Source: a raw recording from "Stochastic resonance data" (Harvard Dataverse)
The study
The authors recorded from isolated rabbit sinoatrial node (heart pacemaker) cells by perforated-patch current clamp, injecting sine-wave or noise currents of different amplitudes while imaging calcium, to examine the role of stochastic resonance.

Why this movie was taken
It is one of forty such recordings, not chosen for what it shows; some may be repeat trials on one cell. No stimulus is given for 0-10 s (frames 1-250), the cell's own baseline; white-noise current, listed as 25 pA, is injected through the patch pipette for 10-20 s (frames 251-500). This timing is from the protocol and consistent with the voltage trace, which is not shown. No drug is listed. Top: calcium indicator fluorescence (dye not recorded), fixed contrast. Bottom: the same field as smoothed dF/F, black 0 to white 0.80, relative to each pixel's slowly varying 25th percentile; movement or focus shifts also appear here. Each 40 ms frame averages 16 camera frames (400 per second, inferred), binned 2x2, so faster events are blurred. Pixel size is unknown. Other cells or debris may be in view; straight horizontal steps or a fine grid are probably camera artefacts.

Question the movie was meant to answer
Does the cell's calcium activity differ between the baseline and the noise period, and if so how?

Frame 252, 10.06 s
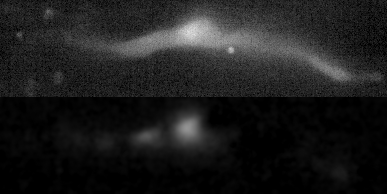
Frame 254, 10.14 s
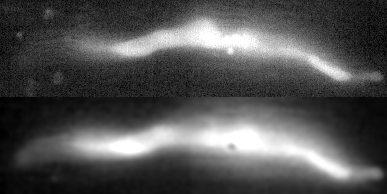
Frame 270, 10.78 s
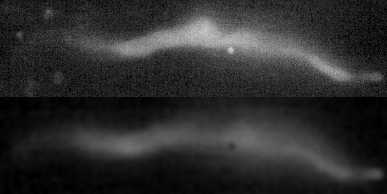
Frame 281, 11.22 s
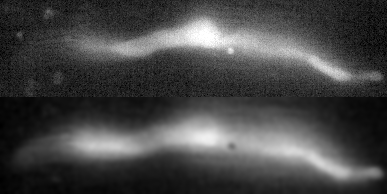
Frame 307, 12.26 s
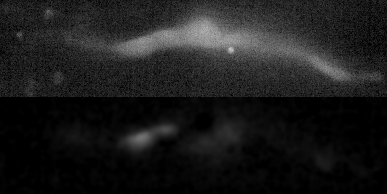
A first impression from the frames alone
Beats under noise start from less visible local release, at an unchanged rate. This bears most directly on the question. The notes' measurements give about half the pre-beat local calcium during noise, with similar median interval and mean peak. Beats at 13.07, 16.39 and 17.11 s rise along the whole cell after only weak release. Inference: voltage fluctuations may lift the membrane to threshold before stores supply much exchanger current, so noise would change how beats are triggered rather than how often. A slow drift is a serious rival: resting fluorescence fell about 8%, the difference weakens against later baseline beats only, and there is no return to baseline.

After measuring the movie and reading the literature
Less calcium release before beats, probably slow decline
In this one heart pacemaker cell, the local calcium release seen just before each beat was on average weaker in the 15 beats under noise current than in the 14 before it, but it was already falling before the noise began and the difference disappears with a stricter definition of when a beat starts, so the movie cannot show that noise changed how beats are triggered.

The tests that would settle this claim could not be run: voltage and current at each beat, noise-free recordings of the same length, and a return to baseline. The tests that could be run mostly go against a noise effect in this recording.

Pacemaker cells release calcium locally before each beat, and the exchanger current this drives helps bring the membrane to threshold. The claim was that under noise this cell's beats start from about half the visible release at the same rate. Rate and peak are indeed unchanged over 14 baseline and 15 noise beats. The halving appears with two of four onset definitions (0.33 to 0.21, p=0.008; 0.20 to 0.11, p=0.028) and not with the other two (p=0.20, 0.78). Those showing it let slow spread of the beat itself count as 'pre-beat', which 40 ms averaging encourages.

The fall also starts too early. Steepest-frame values run 0.38, 0.26, 0.24, 0.18 in 5 s blocks and no step remains once time is fitted. A sham split at 5 s inside the baseline is positive for that definition (p=0.029; negative for the other, p=0.35), while 5-10 s and 10-15 s do not differ. Resting fluorescence falls about 13% without movement. What is seen is a decline; its cause is untested.

The three named beats really rise almost together (4, 5, 13 ms), and 5 of 15 noise beats are tighter than any baseline beat. But four others spread over 64-101 ms, and the whole-period difference is not significant (p=0.085).

Other recordings: weaker pre-beat release is clear in 0 of 3. A related change is clear in 1 of 3: in 597 all 19 baseline beats spread over 28-75 ms, led by one end, and 16 of 18 noise beats spread less than that minimum. It has a negative sham, survives interval matching (40 vs 15 ms, p=0.0003), and simulated frame averaging does not bias the measure. Against a general effect: 616 shows nothing, 592 has too few beats, 597's interval lengthened and its mean pre-beat release hardly changed, and the result was found after the fact.

The nearest paper opened is the source, PMC13174630, which reports larger releases under noise in dormant cells and treats firing cells by rate and rhythm; its supplement was unavailable. PMC3695077 already describes beat-to-beat variation in pre-beat release. Only the synchrony change in 597 might be new.

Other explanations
1. Noise lifts the membrane to threshold before release has spread (about 25% for 605; mechanism untested because voltage and current were not available). For: tight beats in 605; in 597 (31.25 pA) 16 of 18 noise beats have a spread below the minimum (28 ms) of all 19 baseline beats (28-75 ms); the two exceptions are at 10.0 and 10.9 s. 5-10 vs 10-15 s p=0.005, sham at 5 s p=0.90, interval-matched 40 vs 15 ms (18 vs 12 beats, p=0.0003). Against: no step at 10 s in 605; nothing in 616; 597's pre-beat release itself hardly changes (p=0.35 steepest frame), and its interval lengthened (0.48 to 0.56 s); 616's adjusted step of -17.8+-7.4 ms rests on a rising fitted trend and its raw comparison is null (p=0.42).
2. Longer diastole tightens beats. For: spread falls with preceding interval in the baseline (rho -0.77 in 605, -0.67 in 597). Against: interval unchanged in 605; matching intervals does not remove the 597 difference. In 605 interval matching leaves 58 vs 28 ms, p=0.09.
3. Chance among many definitions (overlaps the leading explanation): p from 0.008 to 0.78.
4. Focus, motion: disfavoured.
5. 40 ms averaging: blurs events and mixes upstroke into the 'pre-beat' window, so it can make the definition-dependent part; it is the same in both periods and so cannot by itself make a step. Simulated spreads of 0-60 ms are recovered without median bias, single beats about +-10 ms. The depositors' possible time filtering is untested.

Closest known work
PMC13174630 (opened, source; nearest): noise enlarges and couples local release in dormant cells; firing cells analysed for rate and rhythm. PMC3695077 (opened, passages): rabbit pacemaker cells, 2D calcium imaging with perforated patch; timing and overlap of local releases vary from beat to beat and predict cycle length; no noise current. PMC5500000 (opened, passages): detection of local releases, notes dependence on bleaching, dye leak and parameters. PMC4327306 (search abstract only): coupled clocks. Left as new: only the possible change, in one recording (597), from one-end-led to near-simultaneous calcium rise under noise; no match in 8 searches, titles and abstracts only.

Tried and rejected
Foot and half-rise onsets (no difference); background subtraction and longer F0 windows (similar pattern); a step at 10 s after fitting time (none); sham splits; movement (none); 577 and 612 as replicates (no baseline beats, not beating). The 597 result is exploratory, found after several measures and movies; it survives a permutation with a free split point within that movie (0 of 300), which does not correct for the choice of movie and measure.

